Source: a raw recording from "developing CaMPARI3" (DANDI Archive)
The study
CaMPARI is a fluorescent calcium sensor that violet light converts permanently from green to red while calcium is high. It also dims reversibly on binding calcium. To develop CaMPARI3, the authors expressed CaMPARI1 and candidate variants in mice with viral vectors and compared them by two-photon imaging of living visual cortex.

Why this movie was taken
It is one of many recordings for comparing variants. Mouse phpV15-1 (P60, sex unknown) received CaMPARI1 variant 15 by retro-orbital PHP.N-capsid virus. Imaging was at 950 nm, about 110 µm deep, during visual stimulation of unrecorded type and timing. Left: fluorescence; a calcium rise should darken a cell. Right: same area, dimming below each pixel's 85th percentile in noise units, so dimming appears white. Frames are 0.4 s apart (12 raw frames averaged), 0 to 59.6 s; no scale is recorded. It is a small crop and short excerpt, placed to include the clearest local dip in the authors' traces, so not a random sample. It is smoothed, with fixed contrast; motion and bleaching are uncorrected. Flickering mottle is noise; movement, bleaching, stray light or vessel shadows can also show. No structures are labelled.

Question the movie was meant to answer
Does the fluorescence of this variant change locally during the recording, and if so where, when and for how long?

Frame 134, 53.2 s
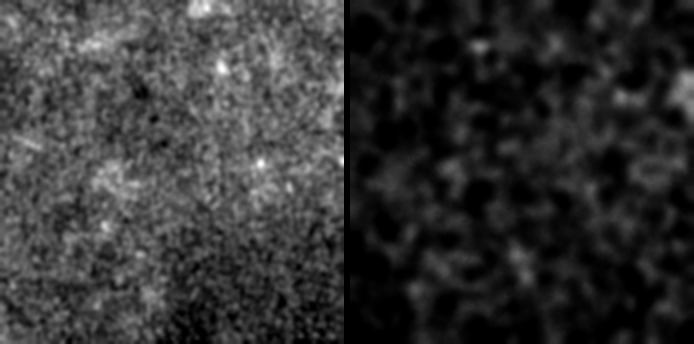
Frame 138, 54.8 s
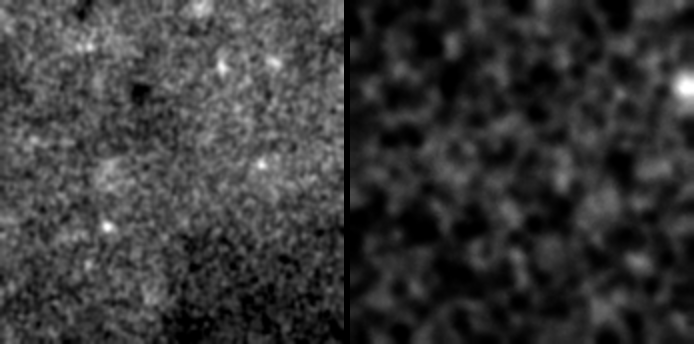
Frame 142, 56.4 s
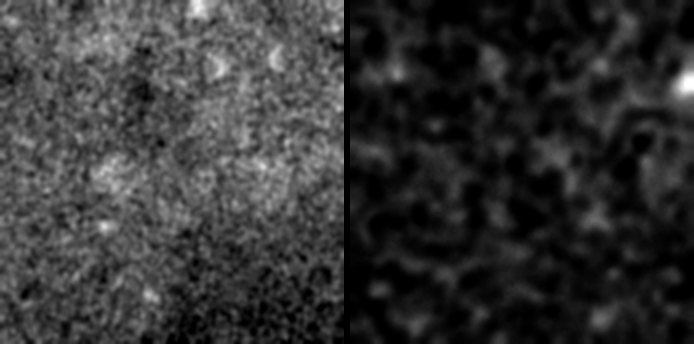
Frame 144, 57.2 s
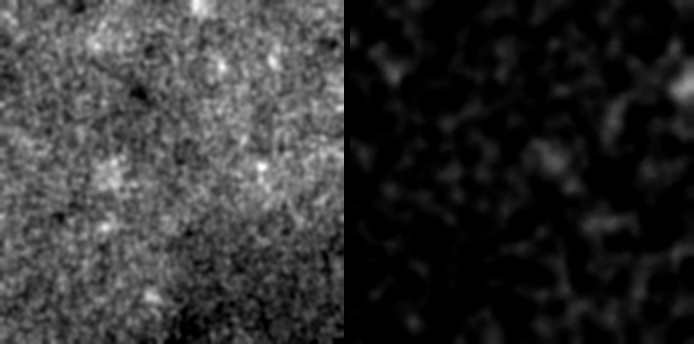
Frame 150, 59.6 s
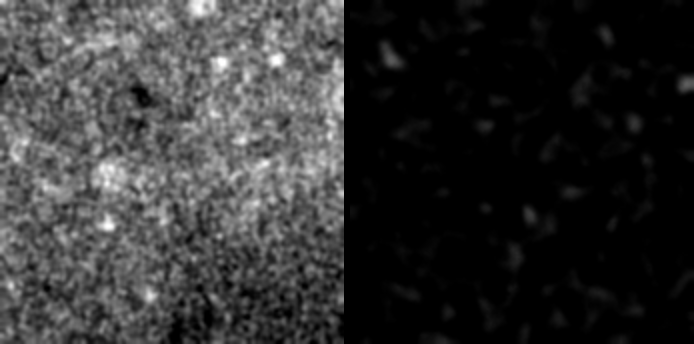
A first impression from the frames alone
Strongest local dimming of the movie, held about 2 s, with incomplete recovery. Seen: a compact patch at the border rises from 53.2 s, far exceeds anything else in the dimming map from 54.4 to 56.4 s, weakens at 57.2 to 57.6 s and leaves a remnant at 59.6 s. It outlasts the peak of the broad dimming. Known: calcium-bound CaMPARI is dimmer. Inference: sustained calcium in a cut-off soma or large process. The residual could be lingering calcium, bleaching or slow displacement.

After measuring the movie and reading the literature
One edge cell dims for about five seconds
One bright, cell-sized structure cut off by the picture's edge fades almost into its surroundings for about five seconds and mostly returns, which fits how this calcium sensor normally reports activity, although a small focus shift was not ruled out.

What cannot be tested comes first: there is no calcium-insensitive control, stimulus log, second focal plane or uncropped field, so the cause of the dimming stays inferred.

What is seen is one event in one structure. A cell-sized bright object cut off at the right border fades almost into its surroundings between about 53 and 58 s and then mostly returns. Its brightness above a local ring falls from 21.9 to 7.8 raw units, a contrast of 0.35 of its earlier value, unchanged by motion correction. None of 400 other positions dropped as much.

The first description needs correcting. The two-second plateau comes from display clipping; the half-width is about five seconds. The event does not far exceed everything else: the left soma at 28 s loses 85% of its ring-subtracted brightness, more than this cell's 69-78%, though more briefly. Incomplete recovery cannot be judged, since this cell had been declining since about 20 s and the clip soon ends.

Several measurements count against a purely cellular event. The field dims at the same time. Four of seven other landmarks lose 17-37% of their contrast, and two lose sharpness. A small spot touching the cell fades too. Half of the cell's variance follows its surroundings, and against its own trace the trough is only about two robust SD. Still, no landmark falls as far as 0.35, three are unaffected including the nearest process, and dividing by the common landmark contrast leaves the event lower than all 125 other windows. Sideways movement is too small by more than tenfold.

I therefore favour a calcium rise in one neuron-like cell, at about 65%, with a focus shift at about 20% and shared dimming alone at about 12%.

In five other movies, 5 of 10 soma-like structures, in 4 movies, dip more than all same-size tissue positions; five do not. That comparison is not brightness-matched.

Processing could not have created the dip: averaging 12 frames and smoothing over 0.4 s are far shorter than it, and it is measured in the fluorescence panel. But the percentile baseline of the dimming panel exaggerates it in a cell that is declining, clipping distorts its duration, and the excerpt was chosen to contain the clearest dip, so its prominence is partly selection.

The nearest work opened, PMC9871923, reports CaMPARI1 neurons in mouse visual cortex dimming during gratings at 950 nm. What is left is one example in an unpublished variant. The stimulus link failed here: two sister movies cycle at eight seconds, this one does not. It is an ordinary sensor response at best.

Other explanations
1. Axial (focus) movement, whole or local: about 20%. For: contrast loss in 4 of 7 landmarks and sharpness loss in 2 of 7, fading adjacent spot, local vertical shift of about 1.2 px by frame 132, slow decline of this cell. Against: the nearest process (p2) keeps 0.97 contrast and unchanged sharpness (20.4 and 20.4); 3 of 7 landmarks are unaffected. Needs a second plane to settle.
2. Shared dimming (blood volume, laser, neuropil) as sole cause: about 12%. For: R2=0.54 with the ring; cell changes are 2.2 times the ring's, as a bright object under multiplicative dimming could show. Against: common landmark factor is 0.97 in the event (1.10 before), and its correlation with the cell is -0.05.
3. In-plane displacement out of the crop: under 2%; simulation needs about 16 px.
4. Bleaching: cannot give the reversible dip; may give the slow decline.
5. Noise or repeated frames: under 1%.

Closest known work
Nearest, PMC9871923 (passages opened): CaMPARI1 and CaMPARI2 in mouse V1, 950 nm, 30 fps, 512x512, gratings 4 s then 4 or 8 s grey; both sensors show fluorescence decreases in some neurons, and the Figure 4A caption describes example traces. Same: sensor family, sign, area, imaging. Differs: wild-type CaMPARI1, local injection, population statistics. Left as new: only one event in an unpublished variant delivered systemically.
PMC6202339 (passages opened): CaMPARI2 in V1, green signal at 950 nm to gratings (4 s, then 8 s blank); Figure 4b caption describes single-cell changes.
PMC10570384 (passages opened): CaMPARI photoconversion snapshots in freely moving mice, including an AAV-PHP.N CaMPARI2 vector; mentions dynamic recording.

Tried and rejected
Stimulus locking: 9640 frames at 30 Hz is close to 40 trials of 8 s, fitting the published 8 directions x 5 repeats x (4+4 s). Backgrounds of v15-4 and v10-4 peak at 8.1 and 8.0 s (70% and 57% of variance at 8 s), but the main movie peaks at 10.5 s with 4% at 8 s, and phases differ between movies. No stimulus claim is made.
Photoconversion as cause of the slow decline: no violet light is recorded; not supported.
My earlier statement that landmarks stay at 0.86-1.00 used whole-clip templates; the stricter pre/event comparison in a check shows 4 of 7 losing 17-37%, so it was narrowed.
First registration script failed; replaced in a check.

